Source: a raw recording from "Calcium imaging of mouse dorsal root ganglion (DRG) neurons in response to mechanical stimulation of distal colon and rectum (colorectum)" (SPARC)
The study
Colorectum, spinal nerves and T12 to S1 DRGs were removed together and superfused with Krebs solution at 32–34°C. The collection was made to characterise how colorectal afferents respond to osmotic and inflammatory solutions, and where their cell bodies lie; mechanical stimuli (distension, mucosal shear) were given first.

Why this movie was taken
One recording of many, not chosen for its content. It films the L2 DRG of mouse 20201009 (saline group), ex vivo and still connected to the colorectum, in widefield. VGLUT2 sensory neurons express GCaMP6f (brighter when calcium rises). Stimulus, read from the file name: graded colorectal distension, steps from 15 to 60 mmHg; onset times not recorded. Only a small share of a ganglion's neurons serve the colon. Left: fluorescence, reduced in size. Right: same field, aligned, rise over baseline relative to surroundings (black none, white 6%), lightly smoothed; it hides whole-field changes, and focus shifts, movement or debris can light it up. Rings or crescents there during tissue shifts are probably dust. 175 frames, one in 7 of 1225, so brief events can be missed. No time stamps (complete recordings of this series last about 30–35 s); scale unknown.

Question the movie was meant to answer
Do any neurons in this ganglion change calcium during colorectal distension, and if so where and when?

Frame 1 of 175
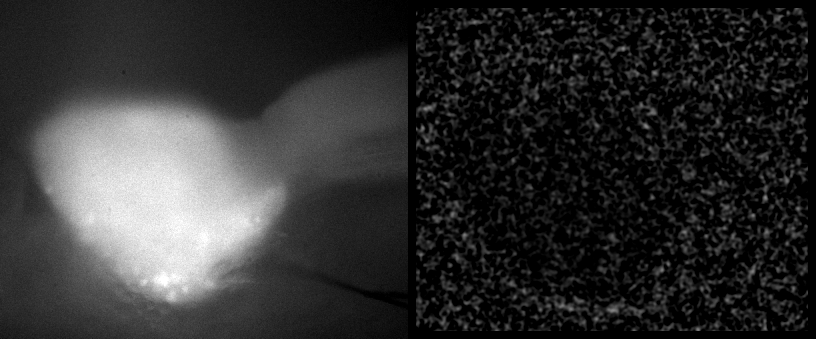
The L2 ganglion houses the cell bodies of sensory neurons whose single axon splits, one branch running to a peripheral target and the other to the spinal cord. Only a small minority here should end in the colorectal wall, since splanchnic colonic afferents have their somata mainly at T10 to L1 (PMC6288476). Distension stretches those endings and opens mechanically gated channels, and if the depolarisation reaches threshold, spikes travel up the nerve and can invade the soma. Voltage-gated calcium channels then admit calcium, which GCaMP6f reports as a fast rise and a slower decay, so climbing from 15 to 60 mmHg should recruit low-threshold afferents first and high-threshold, probably nociceptive, ones later.

At this moment most neurons look quiet, but one soma in the lower ganglion, inward from the tip cluster, may already hold about 1% more calcium signal than at rest, barely clear of the grain. The VGLUT2 neurons give the whole ganglion a strong resting glow, with the dimmer trunk leaving one side probably a nerve or root. Most somata blur together, and only a cluster at the narrow tip and a few along the flank toward the trunk stand out, which may reflect focus, indicator level or resting calcium rather than firing. A faint band along the tip's margin is more likely slight movement of a bright edge than a response.

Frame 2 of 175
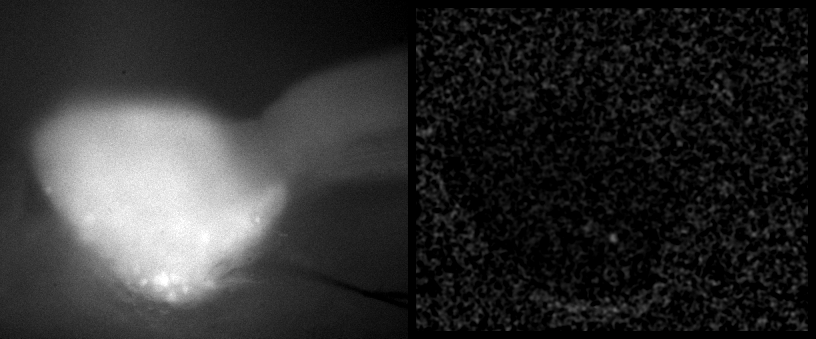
One neuron in the lower ganglion, inward from the tip cluster, is carrying raised calcium. A compact, roughly soma-sized spot now stands well clear of every other point over the cell bodies in the rise map, at a couple of percent at its centre, and it sits over one of the bright points in the fluorescence view. A faint patch was already there in the previous frame, and part of its new prominence comes from the surrounding grain having faded. A rise this small would fit a few spikes invading a soma whose signal is diluted by out-of-focus glow from neighbours. It could be evoked or spontaneous, or residual calcium from earlier firing, and a slight focus change on a bright cell is not excluded by a single frame. The activity was present from the start, so its onset is not on record.

Beside it, on the side away from the trunk, a fainter and broader patch barely clears the grain and could be a second, less sharply focused soma. The other neurons show no distinct rise. The band along the tip margin persists and follows the edge rather than individual somata, which still favours tissue movement.

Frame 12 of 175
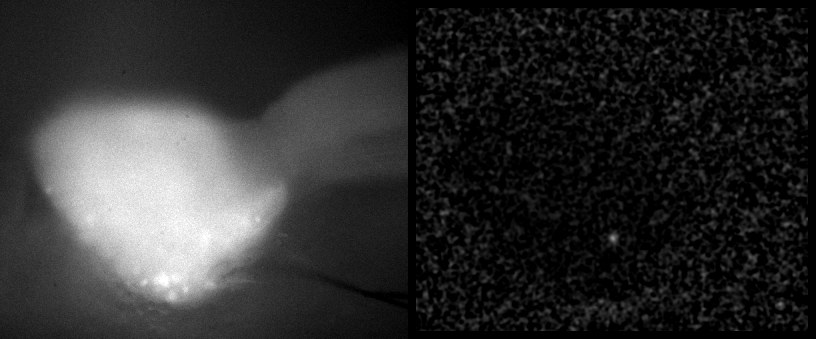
One neuron in the lower ganglion is clearly active: its calcium stays above baseline at the same soma-sized spot throughout this interval. It sags only slightly soon after the last note, climbs to a first peak around the middle, then holds slightly lower. If this recording has the usual length, that spans roughly two seconds. A single spike's GCaMP6f signal would normally fade sooner, so the cell is probably firing repeatedly, each burst adding calcium before the last is cleared. The climb also argues against calcium simply left over from earlier firing. The broader patch beside it fades back to the grain within the first steps.

About midway the whole ganglion shifts very slightly and then holds its new position, and the band along the tip margin fades with it. Other distension recordings from this mouse shift at the same moment, so the nerve is probably being tugged as the first pressure step fills the colon. The neuron was already active before that, so this step did not start its firing, though it may have added to it. The calcium spot does not follow the band, so the two do not share one movement. No other neuron joins in.

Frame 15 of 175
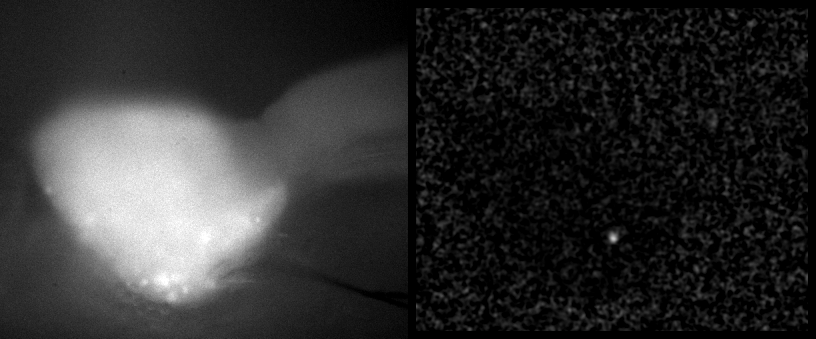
The same lower-ganglion neuron is gaining calcium again, so its inputs are outpacing clearance. Its rise-map spot brightens mainly over the first two steps and then holds, reaching perhaps 4% above baseline. At the usual recording length this takes about half a second. GCaMP6f responds to a single spike faster than that, so a climb without any visible decay probably reflects several closely spaced spikes, with each influx adding to calcium not yet pumped out or taken up by mitochondria.

The spot stays fixed on one bright soma while the neighbouring tip cluster shows no matching rise, making tissue movement or a general focus shift less likely than before. A stretch-sensitive colonic afferent stepping up its firing as pressure rises would look like this, but so would a spontaneous burst.

No other soma is recruited. A faint patch over the trunk, away from the main mass of cell bodies, barely exceeds the grain and is not convincing axonal activity.

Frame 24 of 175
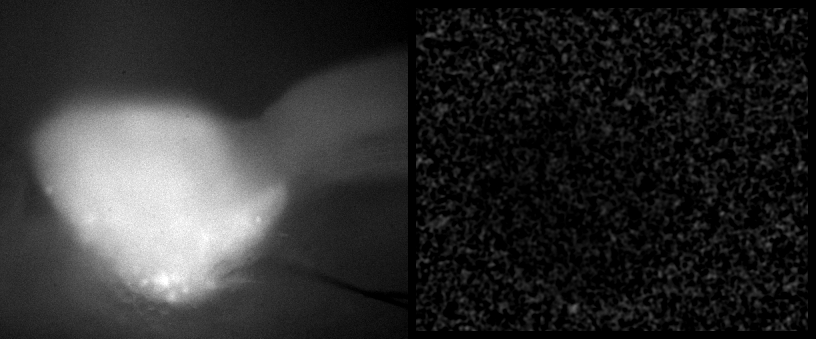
The active neuron in the lower ganglion has slowed its firing to a rate its clearance can outrun, and its calcium is falling toward baseline. Its rise-map spot fades at every step without a rebound; by the end roughly three-quarters of the peak signal is gone and what remains is hard to see against the grain. At the usual recording length the signal halves in about a second and is not quite at rest after nearly two. A single spike's GCaMP6f signal would fade faster, so the spikes probably tapered off rather than stopping at once, while calcium was pumped out and taken into stores and mitochondria. The soma also dims by about 2% relative to its surroundings in the fluorescence view, so some of its initial brightness was activity.

Rise, plateau and gradual decay in one fixed soma, with its neighbours steady, make a discrete firing episode the best reading. The ganglion keeps the slightly shifted position it took up earlier, so the pressure was probably still on. A slowly adapting stretch afferent would be expected to keep firing through that, so this was probably a spontaneous burst or an adapting response. No other soma takes over. A faint speck at the tip's outer edge appears only at the end and could be slight movement.

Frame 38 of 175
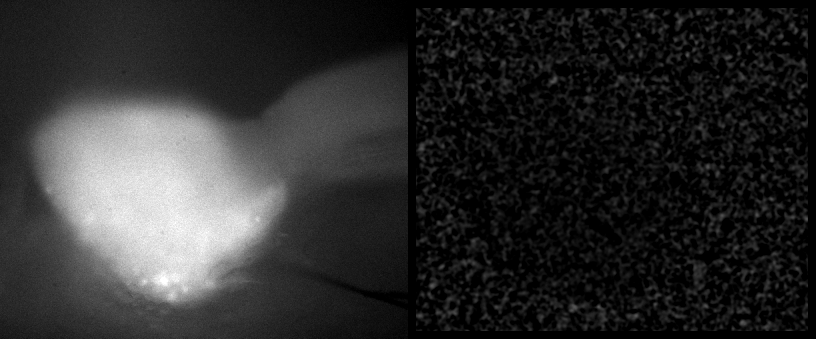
The ganglion goes quiet. The last trace of calcium in the lower-ganglion neuron that fired earlier drains away over roughly the first second, at the usual recording length, and nothing replaces it for the rest of the interval. Its calcium has therefore been cleared and not replenished, which strengthens the reading of one discrete firing episode.

About midway the whole ganglion slips back toward the position it held at the start, and the tip-margin band flickers back weakly with it. Other distension recordings from this mouse slip back at the same moment, so the first pressure step has probably just been released. The neuron had almost finished its decay before then, so it stopped while the colon was still stretched, which fits a spontaneous burst or a response that had adapted. Neither the release nor the rest that follows drives any soma hard enough to show, although isolated spikes in deep, blurred cells could be lost in the grain. A faint patch, new at the end, lies outside the ganglion beside the dark strand, where there are no evident somata, so slight movement explains it better than neuronal calcium.

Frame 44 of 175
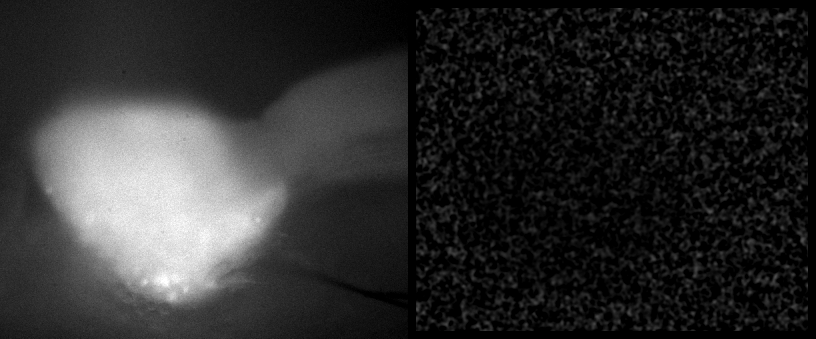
The ganglion's neurons stay silent as the second pressure step probably begins. Early in the interval the ganglion moves again to the position it held during the first step and stays there, as it does at the same moment in other distension recordings from this mouse. No soma, including the neuron that fired earlier, rises above the grain in the second or so that follows at the usual recording length, so none is taking in calcium faster than it clears it to a degree this view can resolve. That neuron has been at rest for longer than its calcium took to decay, so residual calcium is not hiding continued firing at a visible rate. If the colon has just been stretched again, this stretch has not restarted it, which weakens the idea that its first bout was a simple response to distension.

The weak band along the tip margin and the patch outside the ganglion fade as the ganglion moves. Their shared timing, at places with no distinct responding soma, fits a small tissue shift rather than activity.

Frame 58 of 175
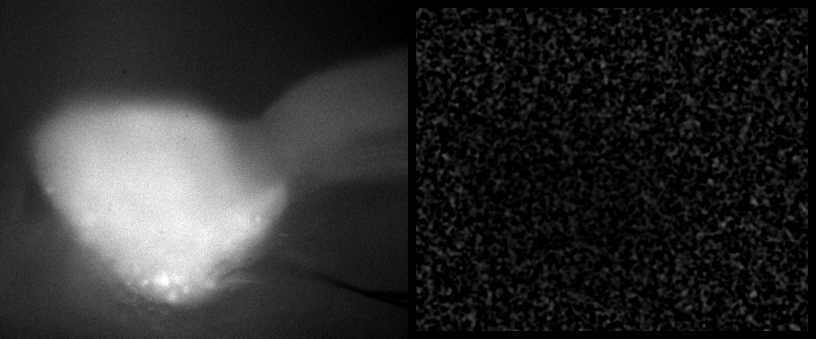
The ganglion remains quiet for what would be another two and a half seconds or so at the usual recording length. No soma rises above the grain, and the neuron that fired earlier has now been at baseline for roughly five seconds. The grain is weakest over the bright cell bodies, so a repeat of that neuron's earlier burst should have shown clearly, although isolated spikes or firing in deep, blurred cells could still go unseen.

The ganglion holds its shifted position throughout, so the second pressure step is probably still being maintained. The neuron's silence through it means that it is neither a steady spontaneous firer nor an afferent that answers every stretch. A low-threshold muscular afferent would be expected to respond at all four pressures (PMC6513768), so its first bout looks more like intermittent spontaneous firing, or a response that did not repeat. No other neuron is visibly recruited, which is plausible given how few of this ganglion's cells supply the colon.

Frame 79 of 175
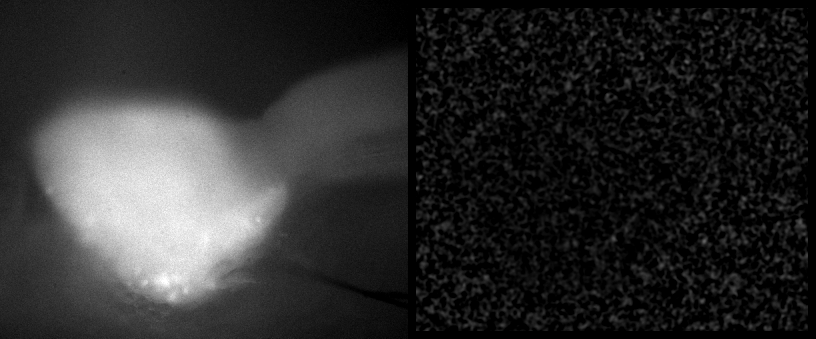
The lower-ganglion neuron that fired earlier begins to take in calcium again near the end of this interval, after about eight seconds at baseline at the usual recording length. Its spot lifts out of the grain over the last quarter, reaches roughly 1% above baseline at the same soma, and sags a little by the last frame. A few spikes arriving faster than their calcium is cleared would do this.

The ganglion slips back early on, rests, and then shifts again, farther than before, and holds there. Other distension recordings from this mouse make the same moves at the same moments, so the second pressure step has probably ended and a third, stronger one begun. The neuron's rise starts within a few tenths of a second of that shift, so it may be answering the stretch. It stayed silent through the second step, however, and movement could brighten a sharp cell slightly, so only further growth at that spot would make the link convincing. No other soma rises clearly, and the release of the second step draws no visible response.

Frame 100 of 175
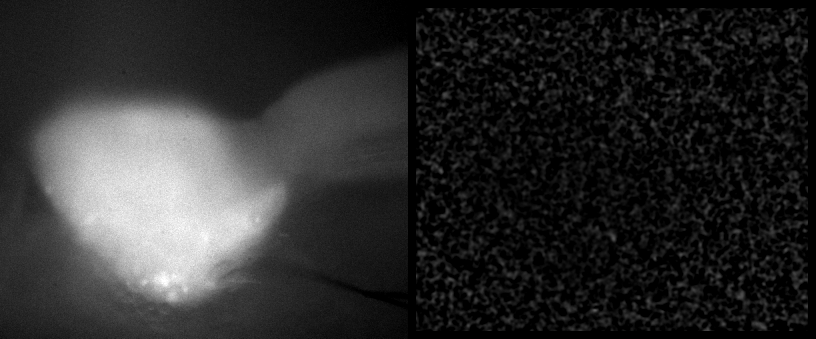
The neuron in the lower ganglion that fired earlier is firing again, so its first burst was not a one-off. Its calcium climbs over the first third of the interval to about 2 to 3% above baseline, stays near that level through the middle, then falls steadily at the end without quite reaching the grain. At the usual recording length it is raised for all of these four seconds, too long for a single spike, so repeated spikes must keep topping up calcium. In the fluorescence view its brightening matches the first episode.

The plateau lasts while the ganglion is held in its shifted position, and the steep fall begins as the ganglion slips back, which probably marks the end of the third pressure step. Discharge that starts and ends with a step is what a stretch-sensitive afferent should give. Its silence during the second step could then mean a higher threshold, but the first bout began before any step, so spontaneous bursting is not excluded. As that neuron fades, a broader, fainter patch beside it, on the side away from the trunk, rises to nearly 1% for about a second and wanes. It is probably a second soma with a few spikes of its own. The tip margin stays quiet.

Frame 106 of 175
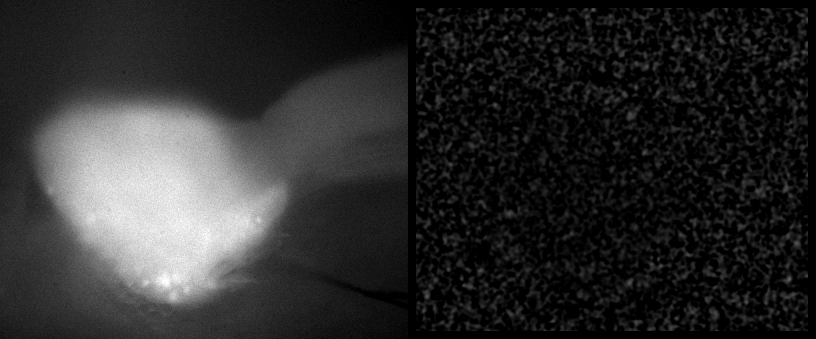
The lower-ganglion neuron is finishing its second firing episode. Its remaining signal, under 1% above baseline, drains over about three steps into the range of the grain, and does not rebound in what would be about a second at the usual recording length. Pumps, stores and mitochondria are clearing the calcium that its spikes let in, and any spikes still reaching the soma are too few to rebuild a visible signal. The fainter patch beside it is also lost.

Both episodes have now decayed, so this neuron fires in separate bouts rather than holding a steady discharge. The second ran for about as long as the ganglion was held in its third shifted position, so a pressure response is possible, alongside intermittent spontaneous bursting.

At the very end the ganglion jumps farther than at any earlier step, probably as the fourth and strongest pressure arrives. A faint speck appears at the same time on the flank away from the trunk, close to a bright point that may be a soma. It could be a newly recruited neuron or an effect of the jump, and would have to outlast the movement to count as a response.

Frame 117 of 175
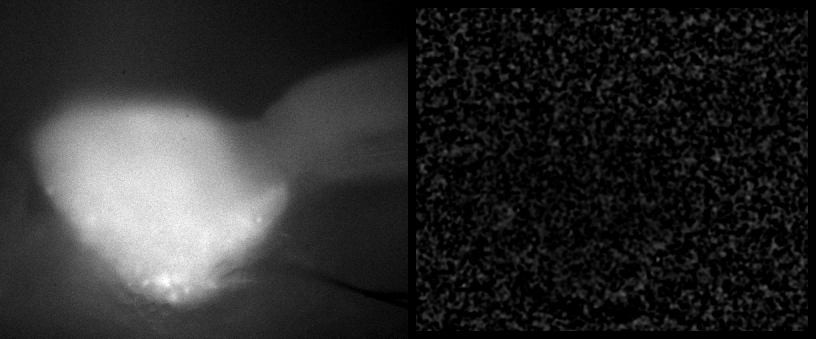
A neuron on the flank away from the trunk now appears to have fired a short bout. It lies where the faint speck appeared, so that speck was probably its start rather than grain. Its soma-sized spot grows to perhaps 2% above baseline before mid-interval, then fades to a trace. At the usual recording length the whole episode takes about two seconds. Such a small, brief rise probably reflects a few spikes, with calcium extrusion and uptake soon catching up.

Its start coincides with the ganglion's largest jump, but the ganglion then stays put while the spot rises, peaks and decays. A movement effect should have lasted as long as the displacement, so calcium is likelier, though the jump keeps the evidence modest. The cell lies far from the lower-ganglion neuron and is a separate one. If the jump marks the top pressure step, a rapidly adapting, high-threshold afferent would behave this way; mesenteric afferents on the splanchnic route often adapt rapidly and have noxious thresholds (PMC6288476). Independent spontaneous firing fits too. The lower-ganglion neuron, active during the previous step, stays silent. A dark band and scattered patches near the tip follow the shifted edge and settle on no soma.

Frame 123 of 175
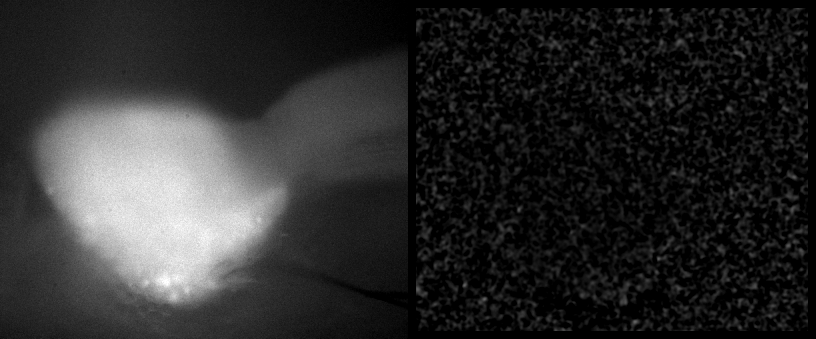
The ganglion is almost quiet again: the flank neuron's suspected bout has ended and no other cell has clearly taken over. The trace left at its site sinks into the grain within the first steps and does not return for the rest of what would be about a second at the usual recording length. If the rise was neuronal, its calcium has been cleared and any further spikes are too few to rebuild a visible signal. The loss fits decay after a short bout, and it happened without the ganglion moving back, which favours calcium over a shift at the edge; the cell still remains a weaker candidate than the lower-ganglion neuron.

That neuron also stays at baseline. The ganglion is still held at its largest displacement, so the colon is probably still at its highest pressure, and neither cell shows the sustained discharge expected of a slowly adapting stretch afferent. The lower-ganglion neuron's silence here is hard to square with its activity during the weaker step before, unless it had adapted or that bout was spontaneous. Faint patches beside the tip settle on no soma and go with the displaced edge.

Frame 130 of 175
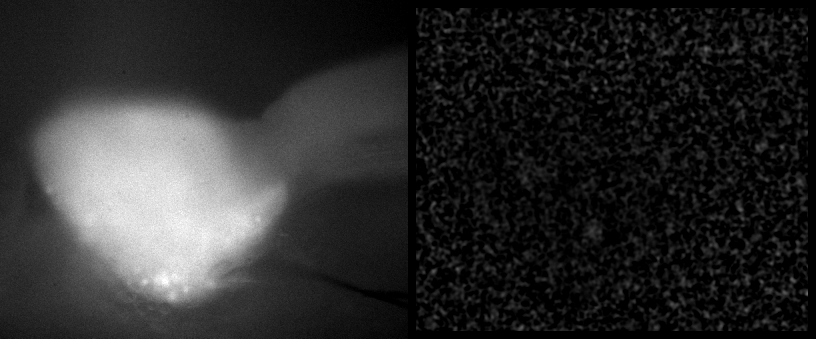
A second neuron in the lower ganglion has begun to fire. It lies beside the one that fired earlier, on the side away from the trunk, and its spot is about twice as wide, as expected of a soma slightly out of focus. Its calcium lifts out of the grain within two steps, is strongest in the next at more than 1% above baseline, then declines slowly to the end. At the usual recording length it is raised for about a second, so a few closely spaced spikes are likely. The neuron that fired the first two bouts stays at rest.

This rise starts while the ganglion is still held at its largest displacement, late in what is probably the top pressure step, and is already fading when the ganglion snaps back at the end, so neither the onset of the stretch nor its release triggered it. The displaced tip margin does not change as the cell brightens, which argues against movement. A late-recruited afferent or spontaneous firing would both fit.

A more diffuse, fainter patch emerges deeper in the main mass of cell bodies about midway and persists. It could be a blurred, deep soma, but is only just above the grain. The flank neuron stays quiet.

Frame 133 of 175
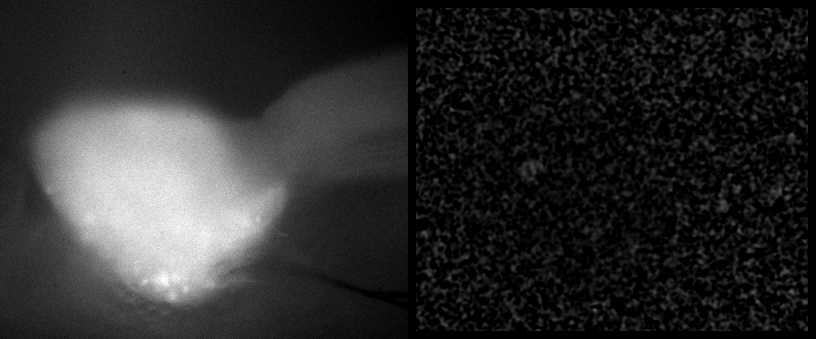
A neuron deep in the main mass of cell bodies is probably taking in calcium while the second lower-ganglion neuron winds down. The diffuse patch tightens into a roughly soma-sized spot over the first two steps and then holds, at perhaps 1% above baseline. No distinct soma shows there in the fluorescence view, so a cell out of focus is likely, its signal diluted by the glow of its neighbours; a few spikes could therefore look this small. In another recording of this ganglion, focused at a different depth, a sharper spot lights up at the same place, which supports a real soma. Its fixed position, away from any bright edge, also makes movement an unlikely cause.

The second lower-ganglion neuron's spot keeps fading and is nearly lost by the end, about half a second at the usual recording length, so clearance is winning. The first one stays at rest. The ganglion has just returned from its largest displacement, so the top pressure step is probably over, and the deep cell is gaining calcium as the colon relaxes. Its patch appeared before the release, however, so two independent spontaneous bouts remain as likely as a shared stimulus. Faint patches outside the ganglion look like grain.

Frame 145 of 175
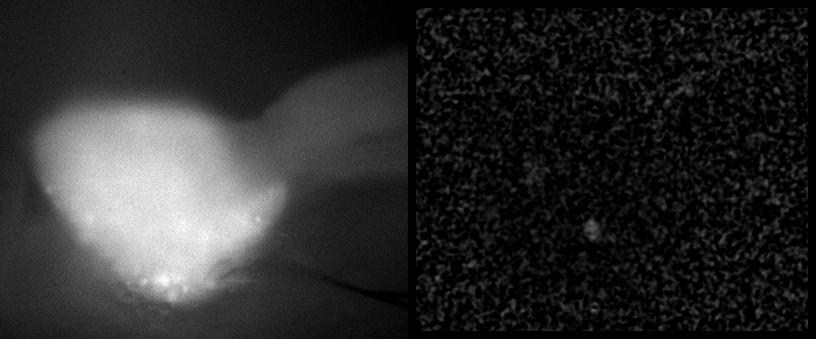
The second lower-ganglion neuron, the broader spot on the side away from the trunk, has started another bout. Its site is near the grain for the first third of the interval, then climbs over roughly a second at the usual recording length to about 2% above baseline, with a slight fall at the very end. Several spikes arriving faster than calcium is cleared would do this. Its pause since the previous bout was only about a second. The first neuron, silent since its bout ended several seconds ago, shows only a slight lift at the last steps.

The deep neuron keeps most of its signal throughout, wavering around 0.5 to 0.8%, so its calcium has been raised for more than three seconds. That is too long for one spike, and suggests sparse, repeated firing in a cell out of focus.

The ganglion stays in its resting position, so the last pressure step is probably over and these two cells are firing after it. After-discharge is possible, but no step has driven either cell consistently, so spontaneous bursting fits at least as well. A small ring at the tip margin is probably dust.

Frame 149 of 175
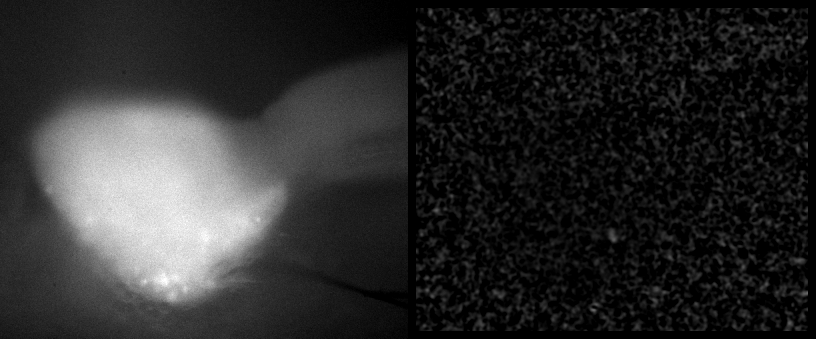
The second lower-ganglion neuron is winding down while the first, slightly nearer the trunk, starts its third bout. The second cell's calcium falls steadily to the grain within about a second, so its spikes have probably stopped or slowed enough for clearance to win. The first cell's compact spot strengthens as the other fades, to more than 1% above baseline, over the same bright point in the fluorescence view where its first two bouts appeared. The two are visible together for a step before only the first remains.

Two somata explain this better than one shifting: the spots differ in width, each returns to its own fixed place, and the ganglion as a whole is still. Dust flickers at the tip margin, but nothing else moves with it. The first neuron had been silent for about seven seconds, through the whole of what was probably the strongest pressure step, and now fires without one. That weakens the case for it as a simple distension-encoding afferent. Adjacent somata need not share a target, so shared colonic drive is a guess. The deep neuron's trace sinks toward the grain.

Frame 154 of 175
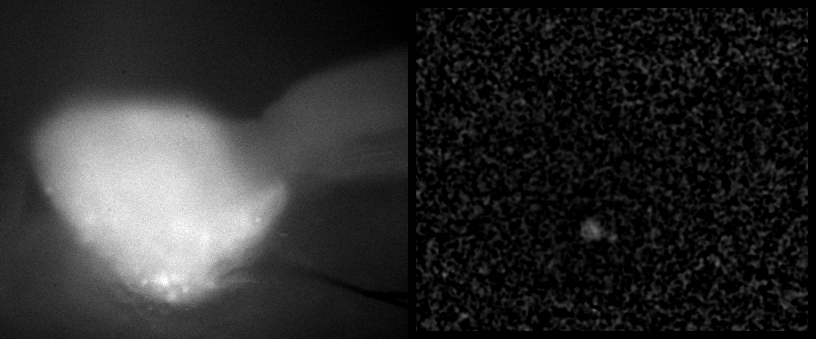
The second lower-ganglion neuron, the broad spot farther from the trunk, is starting its strongest bout yet, while the first falters and then begins to recover. The first cell's signal halves over two steps but stays just above the grain, then edges up again over the last two, so a pause in firing was probably brief. The second cell's patch emerges and strengthens over the last three steps to more than 2% above baseline, about half a second at the usual recording length. Calcium still climbing at the end suggests repeated spikes outpacing clearance.

The patch sits beside the first neuron's bright point rather than on it and is about twice as wide, which fits a separate soma slightly out of focus. Its pause was less than a second, so it is bursting in quick succession. The ganglion stays in its resting position, so rising stretch is not an obvious driver; spontaneous bursting or delayed firing after the last pressure step fit better. Another distension recording of this ganglion, focused at a different depth, shows the same neuron lighting up at about this time, though not at the same earlier times.

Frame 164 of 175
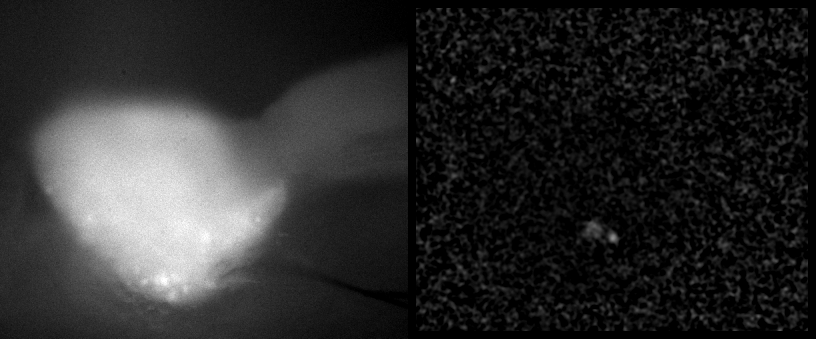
Two adjacent neurons in the lower ganglion are now active together, each on its own time course. The one farther from the trunk gains calcium to perhaps 3% above baseline and holds there until mid-interval, then fades steadily but stays well above the grain, so its spikes have probably slowed enough for clearance to win. The one nearer the trunk, faint at first, builds from about the third step on its bright point and is the sharper and stronger of the two by the end. At the usual recording length this takes about two seconds.

Opposite trends in two spots that both stay visible and fixed, with the ganglion still, make two somata far likelier than one soma shifting. The ganglion remains in its resting position, several seconds after the last displacement, so the pressure is probably not rising now. Staggered recruitment by increasing stretch is therefore an unlikely explanation. Independent spontaneous bursting, or slow after-discharge once the strong step has ended, would fit better.

